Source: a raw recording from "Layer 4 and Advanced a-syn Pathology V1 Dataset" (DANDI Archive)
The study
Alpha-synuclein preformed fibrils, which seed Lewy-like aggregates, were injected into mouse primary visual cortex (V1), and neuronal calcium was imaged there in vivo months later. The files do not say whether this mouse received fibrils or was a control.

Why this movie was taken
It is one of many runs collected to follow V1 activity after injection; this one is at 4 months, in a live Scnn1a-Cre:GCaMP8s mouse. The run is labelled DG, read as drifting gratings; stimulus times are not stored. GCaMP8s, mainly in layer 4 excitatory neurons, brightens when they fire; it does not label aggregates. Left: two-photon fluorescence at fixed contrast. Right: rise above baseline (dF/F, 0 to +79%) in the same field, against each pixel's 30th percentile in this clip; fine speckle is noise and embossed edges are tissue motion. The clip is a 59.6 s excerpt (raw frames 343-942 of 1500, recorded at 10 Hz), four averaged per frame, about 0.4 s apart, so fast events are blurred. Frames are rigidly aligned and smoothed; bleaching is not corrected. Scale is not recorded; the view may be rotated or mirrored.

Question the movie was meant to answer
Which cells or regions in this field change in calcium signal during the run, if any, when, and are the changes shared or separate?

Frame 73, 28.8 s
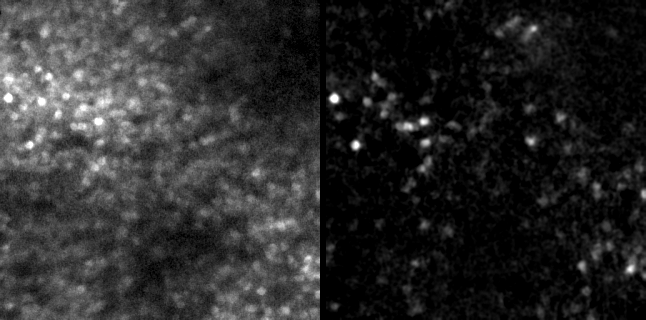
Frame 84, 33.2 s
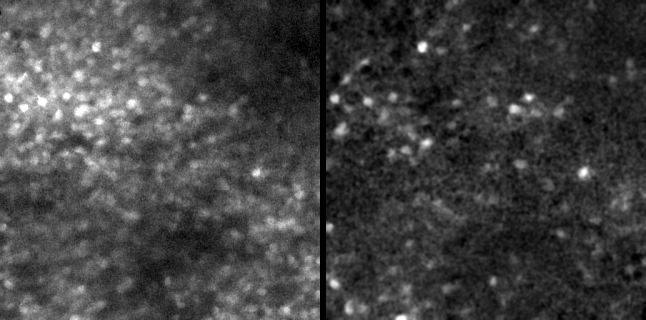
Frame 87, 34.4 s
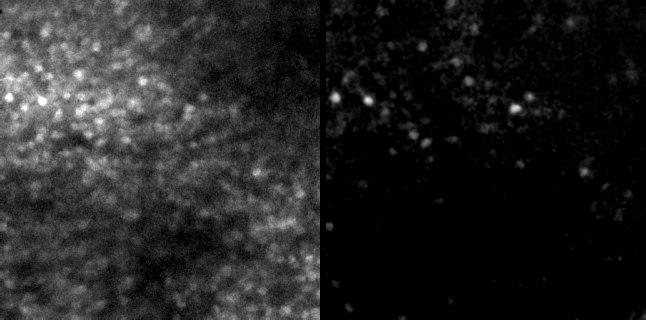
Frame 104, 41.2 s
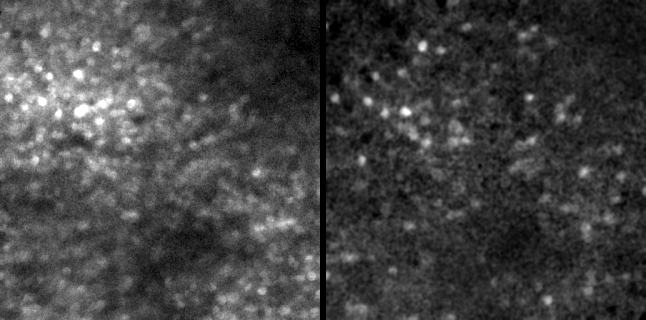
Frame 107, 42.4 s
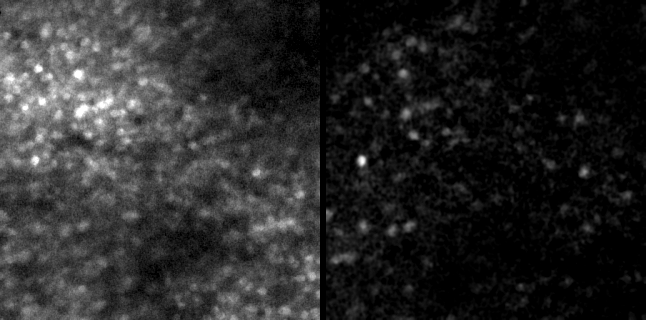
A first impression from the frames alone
The same three neurons return about 32 s later, which equals eight 4 s cycles. Seen: three of the strongest compact cells at 25.2 s reappear at matching positions at 56.0-57.6 s: one near the dark patch, one in the lower-edge cluster, and the left pair member. Inference: an interval near 32 s is what an ordered sequence of eight stimuli at 4 s each would give, so these cells may prefer the same direction or its neighbour. Against a simple fixed sequence, the subset near 4.8 s does not clearly return near 37 s, and the left pair member also fires at 53.2 s, one cycle early. The outer-field cell at 16.8 s and one at 48.0 s lie close together, but may not be the same neuron.

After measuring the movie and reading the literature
Same neurons recur, but not every 32 seconds
Three bright visual-cortex neurons really do fire again about 32 seconds later, in a recording with a shared 4-second rhythm that is probably the visual stimulus, but nothing else shows that the recording repeats every 32 seconds and the stimulus order is unknown.

The return the first reader saw is real for three of three named cells, once each. With neuropil subtracted, the neuron by the dark patch rises 105% at 24.8 s and 100% at 56.0 s, the lower-edge neuron 77% at 25.2 s and 62% at 57.2 s, and the left pair member 66% and 68%, all 13-20 times the noise. The first two keep their place to within a pixel; the third is partly blended with its active neighbour at 56 s. The 4.8 s event is the other pair member, and the two outer-field cells are different neurons.

What cannot be tested comes first: there is no stimulus log and only 60 of 150 s was available, so whether both moments carried the same grating, and hence shared tuning, is untested.

The wider support is modest. Eleven of 261 active regions fire in both cycles, about twice chance at every threshold tried, but 17 of the 28 active at 24.4 s do not return. Among 91 cycle pairs this overlap ranks seventh, not significant after correction, although onset similarity ranks first. The 24 s cycle overlaps the first cycle equally, six cycles earlier, yet the first and last do not resemble each other (6 shared, 8.1 expected). So it is partial overlap, not one ensemble returning three times.

A 4 s rhythm is the strongest period in five of five grating runs and not significant in the one spontaneous run. Averaging four raw frames (0.4 s) blurs timing but does not by itself explain a 4 s rhythm: the spontaneous run was processed alike. Excerpting matters more: a 60 s clip holds only seven cycle pairs 32 s apart, so one pair can dominate. Baseline choice and alignment do not explain compact 60-105% changes.

The eight-step loop is weak. Similarity at eight cycles gives p 0.005 alone, 0.067 over all lags, and 0.14 without the noticed pair; none of the four other grating runs shows it. An inserted loop repeated by a fifth of regions would have given 0.08-0.09 against 0.004-0.012 observed, though that simulation lacks brain-state drift.

I favour related gratings re-driving partly shared cells in an unproven order, about 60%. Randomised blocks are realistic: the nearest opened study used them in Scnn1a layer 4 (PMC6971207). Chance or state-driven recurrence remains a serious rival, since the spontaneous run has recurring patterns too. Nothing bears on alpha-synuclein, because the mouse's treatment is unknown. This is ordinary visual cortex behaviour.

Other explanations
1. Fixed sequence of eight 4 s stimuli (first reader's inference): about 12%. For: lag 8 has the largest excess of lags 2-12 here (Z 2.7, single-lag p 0.005). Against: p 0.067 over all 11 lags; without the noticed pair 0.093 v 0.066, p 0.14; 0 of 4 other grating runs. Evoked cycle vectors give lag 8 = 0.004-0.012, while an inserted eight-step sequence repeated by 20% of ROIs gives 0.08-0.09 and beats every other tested lag in 40 of 40 simulations. The simulation has no brain-state drift, so a weak loop masked by drift is not excluded.
2. Chance or brain-state-driven recurrence on the 4 s beat: about 26%. For: the pair was picked by eye, is not significant after correction over 91 pairs, and the spontaneous run has structured recurrence (std 0.105 v 0.062, p<0.001). Against: the excess holds at five thresholds and after removing A-C.
3. Motion, neuropil, averaging or display artefact: about 2% for the three cells. Neuropil was removed, A and B footprints match to under 1 px, about 0.1% of pixels saturate and there are no duplicate frames.

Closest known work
Nearest: PMC6971207 (opened, passages). Scnn1a-Cre layer 4 V1 neurons; eight drifting-grating directions, 3 s each with 5 s grey, pseudo-random within blocks, repeated six times. Same: cell class, stimulus type, repeated tuned responses. Differs: 8 s cycle, one-photon endoscopy, GCaMP6f, no fibrils. Left as new: nothing established; only this dataset's unlogged 4 s rhythm and one 32 s recurrence.
PMC7092962 (opened, passages): about 90% of V1 layer 4 neurons respond to gratings, mean OSI about 0.32. Same: broad, responsive layer 4. Differs: 6.5 s gratings with 13 s blanks, OGB dye, no pathology.
PMC8643497 (opened, keyword passages only): cortical dysfunction after alpha-synuclein seeding; visual terms matched only in its references. Differs: striatal injection.
PMC4338011 (not opened; abstract opening): ensemble patterns of V1 calcium activity awake and anaesthetised.

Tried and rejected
Rolling each ROI independently as null gave Z 8.2 at 32 s but about 12 at 44 s, and many significant lags even in the spontaneous run; rejected because it breaks shared slow structure. Replaced with whole-cycle permutation, evoked vectors with inserted-sequence control, leave-out and pairwise overlap. Pooled lag 8 over five grating runs: Z 1.9 (onsets), 0.8 (high-pass), while lag 3 was higher in both (3.2, 1.5). My earlier statement that one ensemble returned at 0, 24 and 56 s was withdrawn: 0 and 56 s share 6 ROIs against 8.1 expected. Post hoc lead only: lag 5 (20 s) in the 6-month movie (Z 3.5, p 0.004 over lags), not echoed at lag 10 (Z -2.2). Cross-movie cell matching was not attempted.

